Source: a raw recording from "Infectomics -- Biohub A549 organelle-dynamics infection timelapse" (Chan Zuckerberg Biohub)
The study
Live human lung adenocarcinoma A549 cells carrying a fluorescent organelle reporter and a viral-infection sensor are filmed on Mantis, a combined label-free and light-sheet microscope, with or without flavivirus. With this marker there are six uninfected fields (well C1) and six Zika virus fields at MOI 5 (well C2).

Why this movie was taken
It is one uninfected control field, with no virus or vehicle added. Top: fluorescence, green = G3BP1 (cytosolic; gathers in stress granules), magenta = mCherry infection sensor. From general knowledge, not the record, such sensors are anchored in the endoplasmic reticulum and enter the nucleus once cut by the viral protease. Bottom: label-free phase of the same field, one plane. 66 frames, 30 min apart, 3.5 to 36 h after the plate's other wells were infected; 0.186 µm per pixel. Fluorescence is a projection that may not span the cells' depth, at gamma 0.7 and fixed contrast; bright parts can saturate. Bleaching, drift and focus are uncorrected. Fields of one well may overlap. The field was not chosen for any event and may be uneventful.

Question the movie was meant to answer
Without virus, how do G3BP1 and sensor distribution, and the cells' shape and number, behave over this period?

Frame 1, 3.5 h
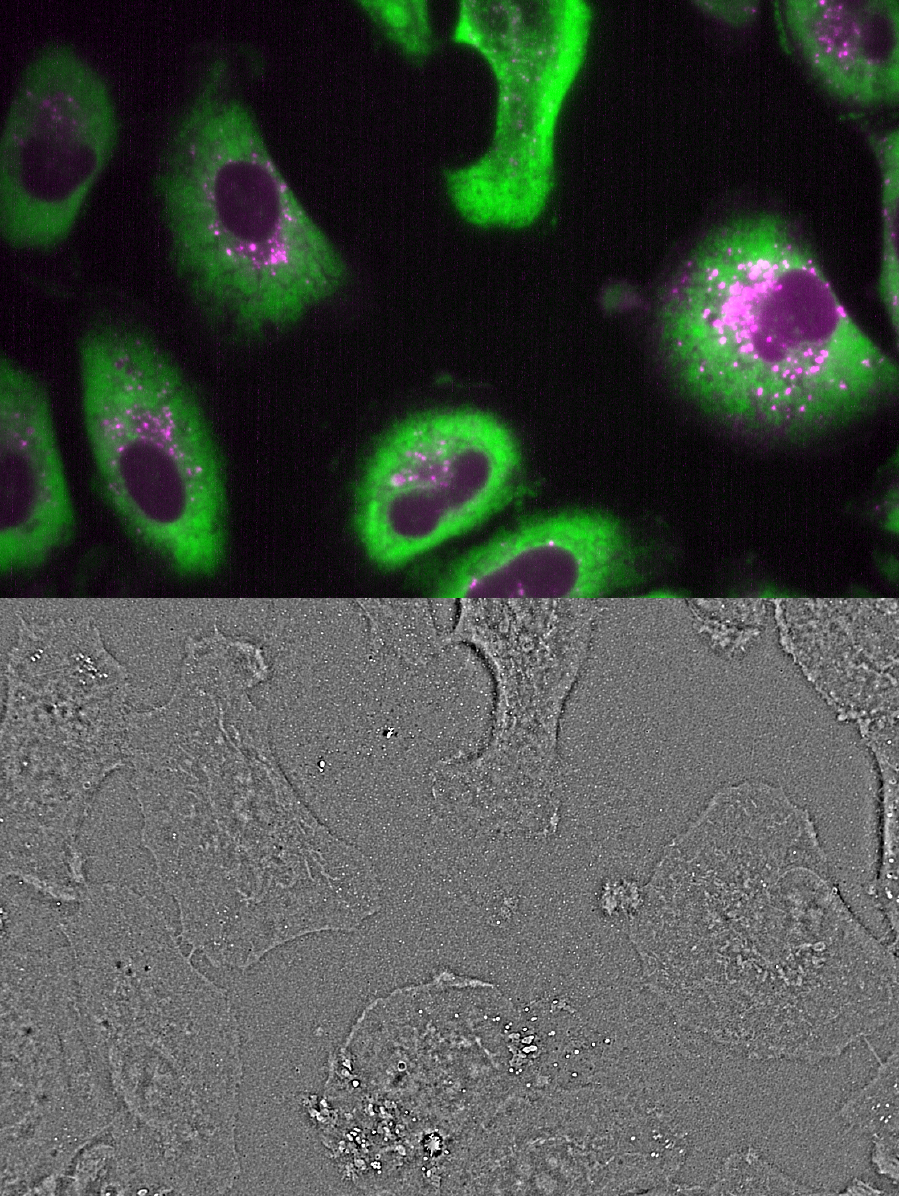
These A549 cells are unstressed and attached, with translation probably running normally. G3BP1 is an RNA-binding protein that stays dispersed in the cytosol until stalled translation releases mRNA, when it condenses with that RNA into stress granules. Here it fills the cytoplasm smoothly, is excluded from nuclei and forms no distinct granules, although its level differs between cells.

The infection sensor should stay tethered to the ER until a flavivirus protease cuts it and frees mCherry to enter the nucleus. Without virus, the nuclei carry only a weak, even signal, dimmer than the perinuclear puncta. That is the baseline, perhaps from slight leakage, uncut sensor around the nucleus or background. The puncta are more compact than an ER network and probably mark sensor in lysosomes, where mCherry resists degradation, or aggregates. One cell holds many more, likely because it expresses more sensor, and its nucleus is also somewhat brighter, so nuclear signal must be judged against each cell's expression.

The cells are sparse and well spread, their thin lamellae in phase reaching beyond the thicker, G3BP1-rich cell body. One has a deeply lobed or double nucleus. With room to move and divide, this field tests whether culture and imaging alone provoke granules, nuclear sensor or cell loss.

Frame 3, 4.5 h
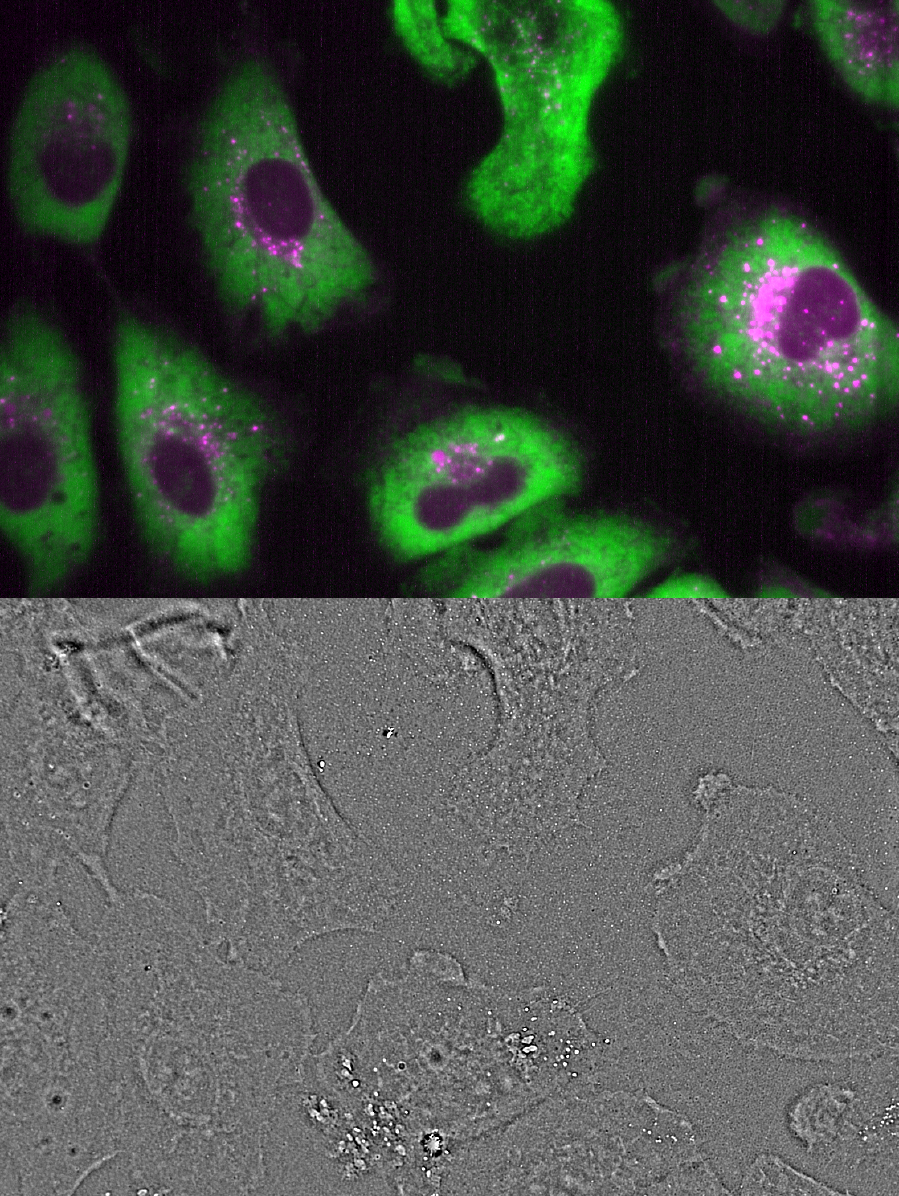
The cells are continually remodelling their edges without any sign of a stress response. Ruffles form and vanish in under an hour, probably through bursts of actin polymerisation. At 4.0 h they stood on either side of the cell with the lobed nucleus; by 4.5 h those were gone, that cell had a new one on its upper margin, and the sensor-rich neighbour had some along its free edge. G3BP1 faintly fills the ruffles, as expected of a cytosolic protein carried into thick folds. The lobed cell has spread wider, its nuclear lobes still joined or overlapping. The cells share a small common shift, so I would not read it as directed migration.

G3BP1 remains diffuse. One bright spot in the lobed cell, seen only at 4.5 h, carries both signals, so a lysosome or aggregate is likelier than a stress granule. Sensor puncta have rearranged, as mobile vesicles would, and nuclear mCherry has not clearly risen, so baseline leakage looks steady.

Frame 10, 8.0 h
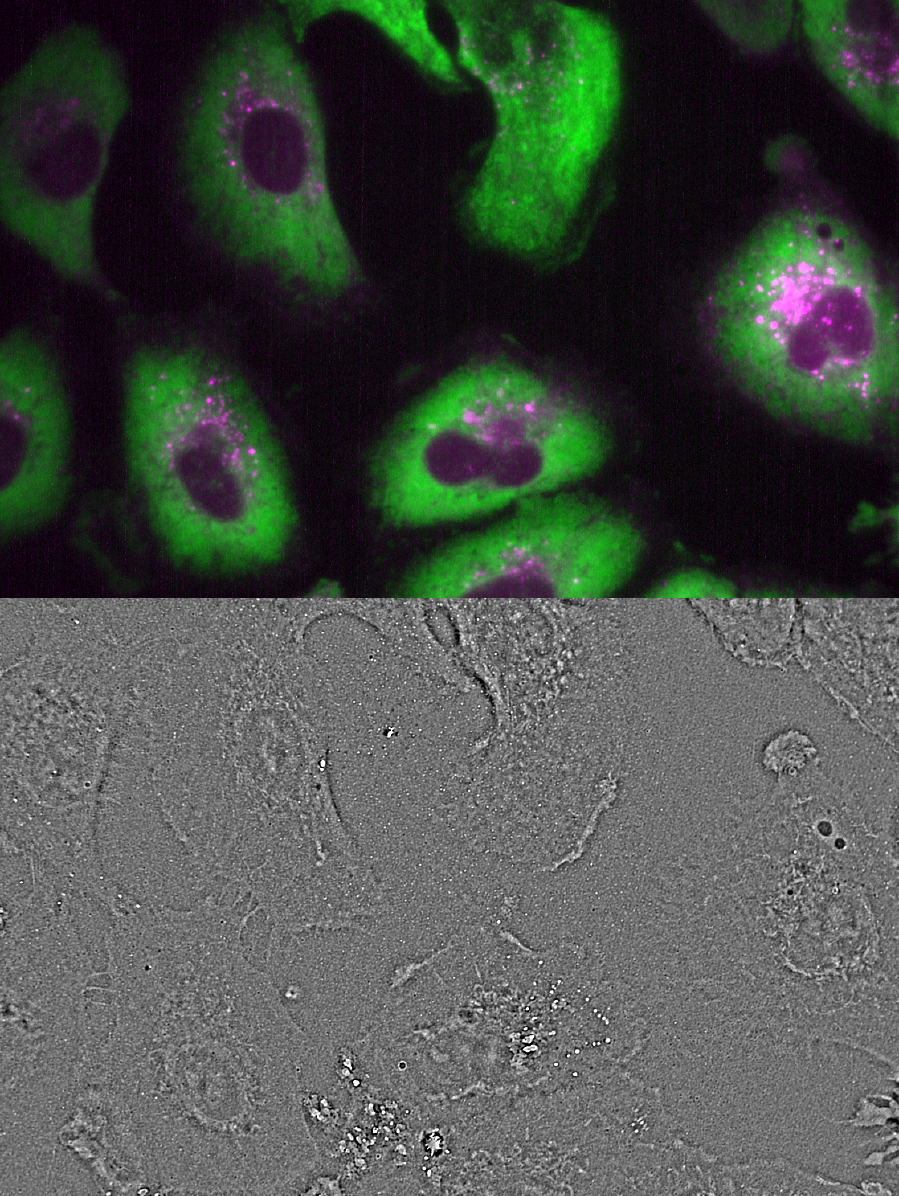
The cells are still crawling and remodelling their edges, and the sensor-rich cell may now be drinking in medium. Its ruffle appears at different places along its margin. At 8.0 h two round, phase-dark vacuoles that exclude G3BP1 lie just behind the newest one, and a similar vacuole sat near its edge at 5.0 h, after the 4.5 h ruffle there. Macropinosomes, formed when ruffles fold back and seal, are the likeliest explanation. A549 cells carry mutant KRAS, which promotes this uptake in other cancer cells, but no closure was caught here.

At the field's upper edge, the long-necked cell widens its free lobe and ruffles there by 8.0 h, while an adjoining arm lengthens. The sensor-rich nucleus now looks indented, probably from reshaping or rotation; there is no sign of mitosis.

G3BP1 remains diffuse, and the two-signal spot had gone by 5.0 h, so it was not a lasting granule. Puncta keep regrouping beside nuclei, while nuclear mCherry shows no sustained rise. No division or death is visible.

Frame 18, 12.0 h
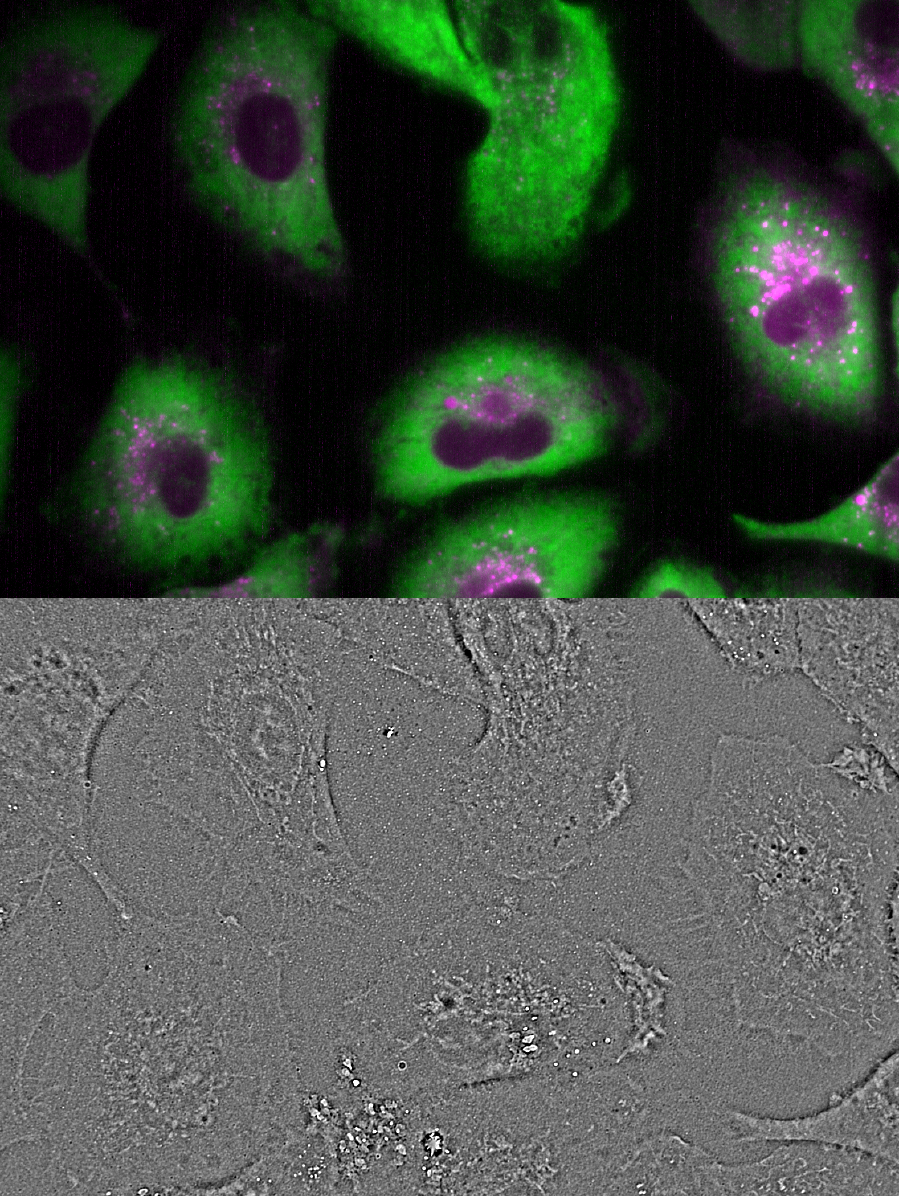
The cells keep migrating and trading their ruffles from edge to edge, and still show no stress response. Cell number in view changes by traffic, not division: a spindle-shaped cell enters beside the sensor-rich cell by 8.5 h, another cell pushes in below, and one at the opposite edge almost leaves. The spindle cell extends an arm with a ruffled tip by 10.0 h, but by 12.0 h the tip is thin and quiet and the nucleus sits at the field edge, so that protrusion probably lost the competition for actin assembly.

The sensor-rich cell's narrow ruffled arm at 10.0 h gives way to a broad, flat lamella by 11.5 h. Its two vacuoles are gone from the margin by 8.5 h, and small ones lie near the nucleus, fitting macropinosomes that shrink and move inward, though none was tracked. Other cells carry similar vacuoles, so uptake is probably common.

G3BP1 remains diffuse, and nuclear mCherry has not risen. The lobed nucleus keeps its bridge.

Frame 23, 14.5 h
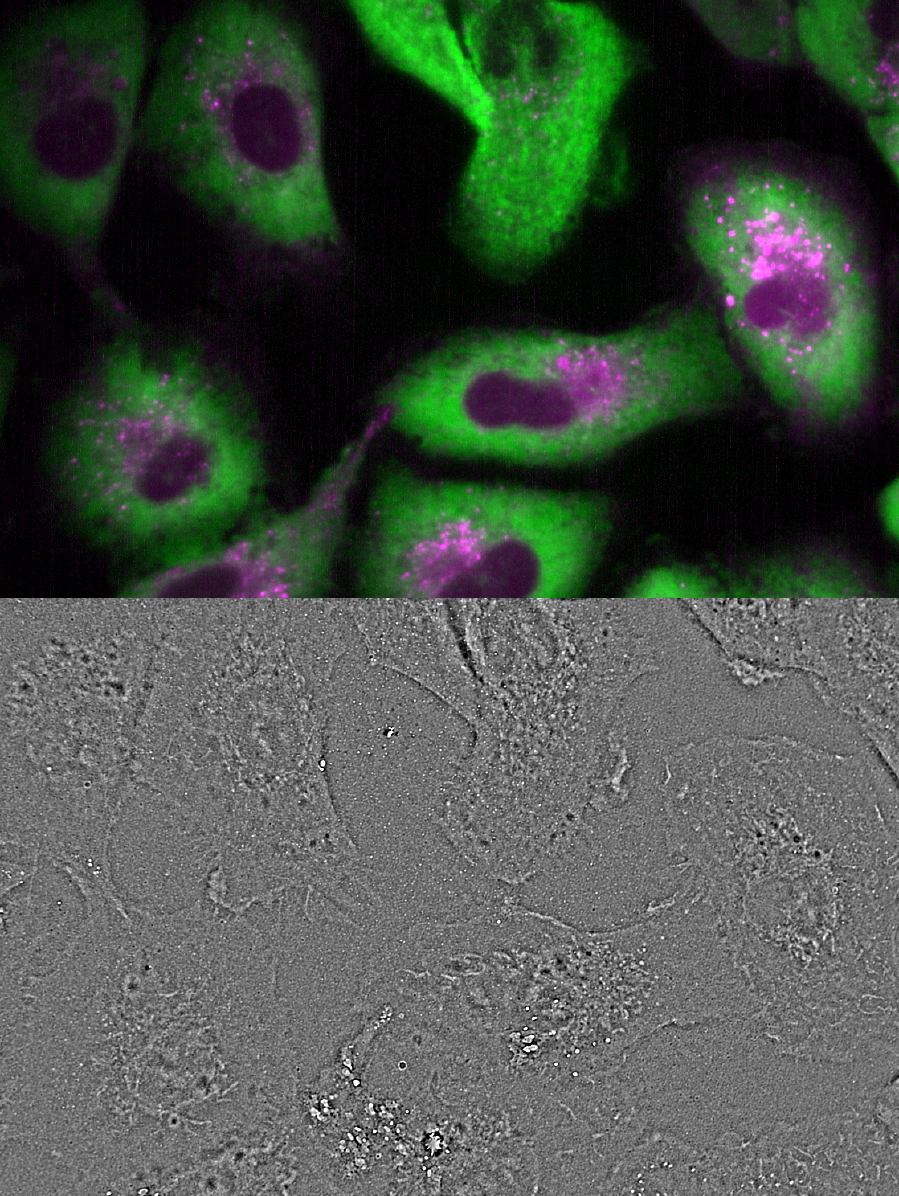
The lobed cell has polarised toward the sensor-rich cell. Its side ruffle becomes a thin, ruffle-tipped arm by 12.5 h; the arm reaches the neighbour at about 13.0-13.5 h, then widens and fills with G3BP1 as cytoplasm follows the lamella. Ruffling at the meeting edge quiets, as in contact inhibition, though a projection cannot separate touching from overlap. The perinuclear sensor cluster shifts from above the nucleus to the side facing the arm, leaving the still-joined lobes behind. Golgi, lysosomes and centrosome often turn this way in migrating cells, so microtubule motors are probably repositioning these membranes, though nuclear rotation may contribute.

A cell below sends a sensor-rich, G3BP1-poor process to the lobed cell's rear, where its blunt tip thins by 14.5 h. The spindle cell's arm narrows and withdraws by 14.0 h, supporting its failed protrusion.

G3BP1 stays diffuse without stress granules, nuclear mCherry shows no sustained rise, and no cell divides or dies.

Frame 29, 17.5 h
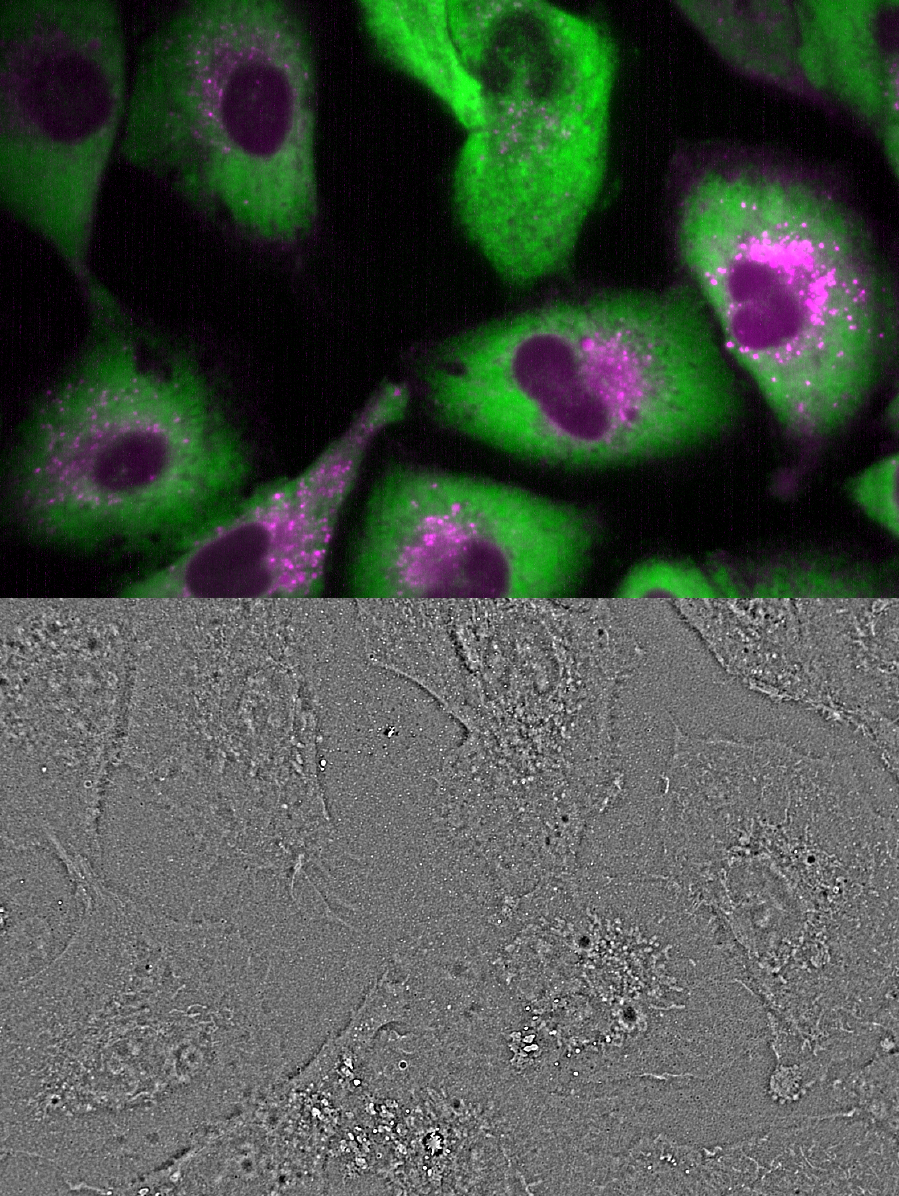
The lobed cell gives up its elongated, polarised shape after meeting the sensor-rich neighbour. Its arm broadens into the cell body by 16.5-17.0 h, and the nucleus turns from lying along the old axis to a diagonal while the sensor cluster stays on the side facing the neighbour. Protrusion has probably stalled there, and microtubule motors could be rotating the nucleus. The long-necked cell's ruffle travels down its edge to meet the lobed cell at 16.0 h, then quiets, again consistent with contact inhibition.

The sensor-rich process below, thin at 14.5 h, is revived: it ruffles at 16.0 h, then widens as G3BP1, puncta and the nucleus follow, so it becomes a working front.

By 17.0 h the lobed cell holds a phase-dark, G3BP1-excluding vacuole beside its nucleus, smaller in fluorescence by 17.5 h. A shrinking macropinosome is likely, though its origin was not seen.

G3BP1 remains diffuse. Nuclear mCherry stays level in the sensor-rich cell and most others. In the lobed cell it rises by about 15% from 14.5 h, even in the lobe far from the sensor cluster. The cell is spreading as its nucleus widens, so slightly higher expression or more leakage could explain so small a change; protease is not needed.

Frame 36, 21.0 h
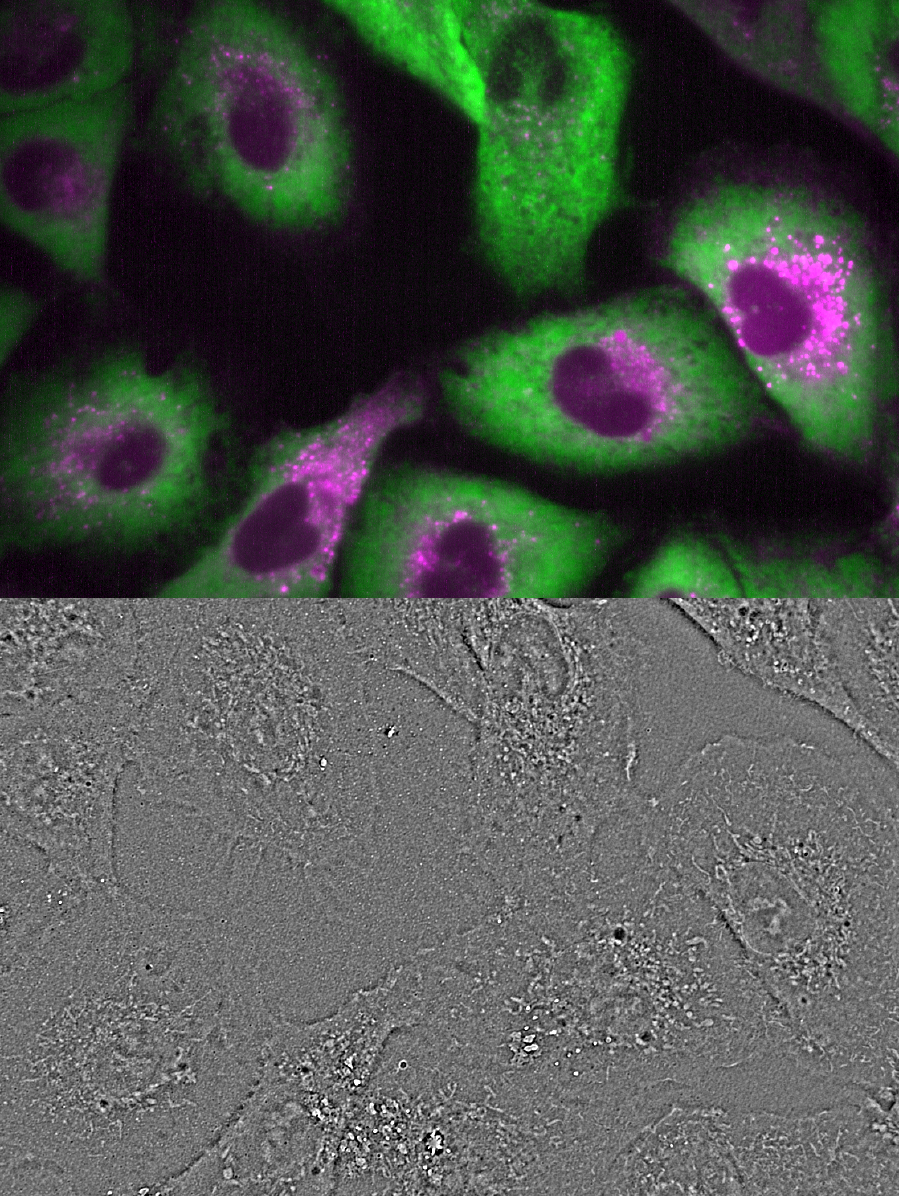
One cell divides here, giving the first new cells not explained by traffic. The flat, single-nucleus cell at the upper-left edge is intact at 18.5 h. At 19.0 h it is already in mitosis: it has drawn in onto retraction fibres, G3BP1 has flooded the former nuclear space, and scattered sensor clumps surround two separate organelle-free zones, probably the parting chromosome sets. By 19.5 h two thick-edged daughters sit side by side, each with a small bar-shaped nucleus excluding G3BP1, and by 21.0 h they have flattened and their nuclei have rounded out. Envelope breakdown, cleavage and nuclear re-formation thus took about an hour. The lower daughter's sensor gathers beside or over its nucleus, probably membranes regrouping after mitosis; overlap in the projection prevents reading it as nuclear entry.

The sensor-rich process below keeps advancing: its tip ruffles at 20.0 h, then thins and broadens while the nucleus follows behind the puncta. The long-necked cell tapers toward the lobed cell, whose nucleus compacts into a kidney shape around the sensor cluster, probably by rotation or reshaping.

G3BP1 shows no distinct granules, only mottling where organelles probably exclude it. Every nucleus brightens a little at 18.5 h, but so does empty background, so that step is in the imaging. Beyond it, established nuclei show no sustained sensor rise. Imaging evidently still permits proliferation.

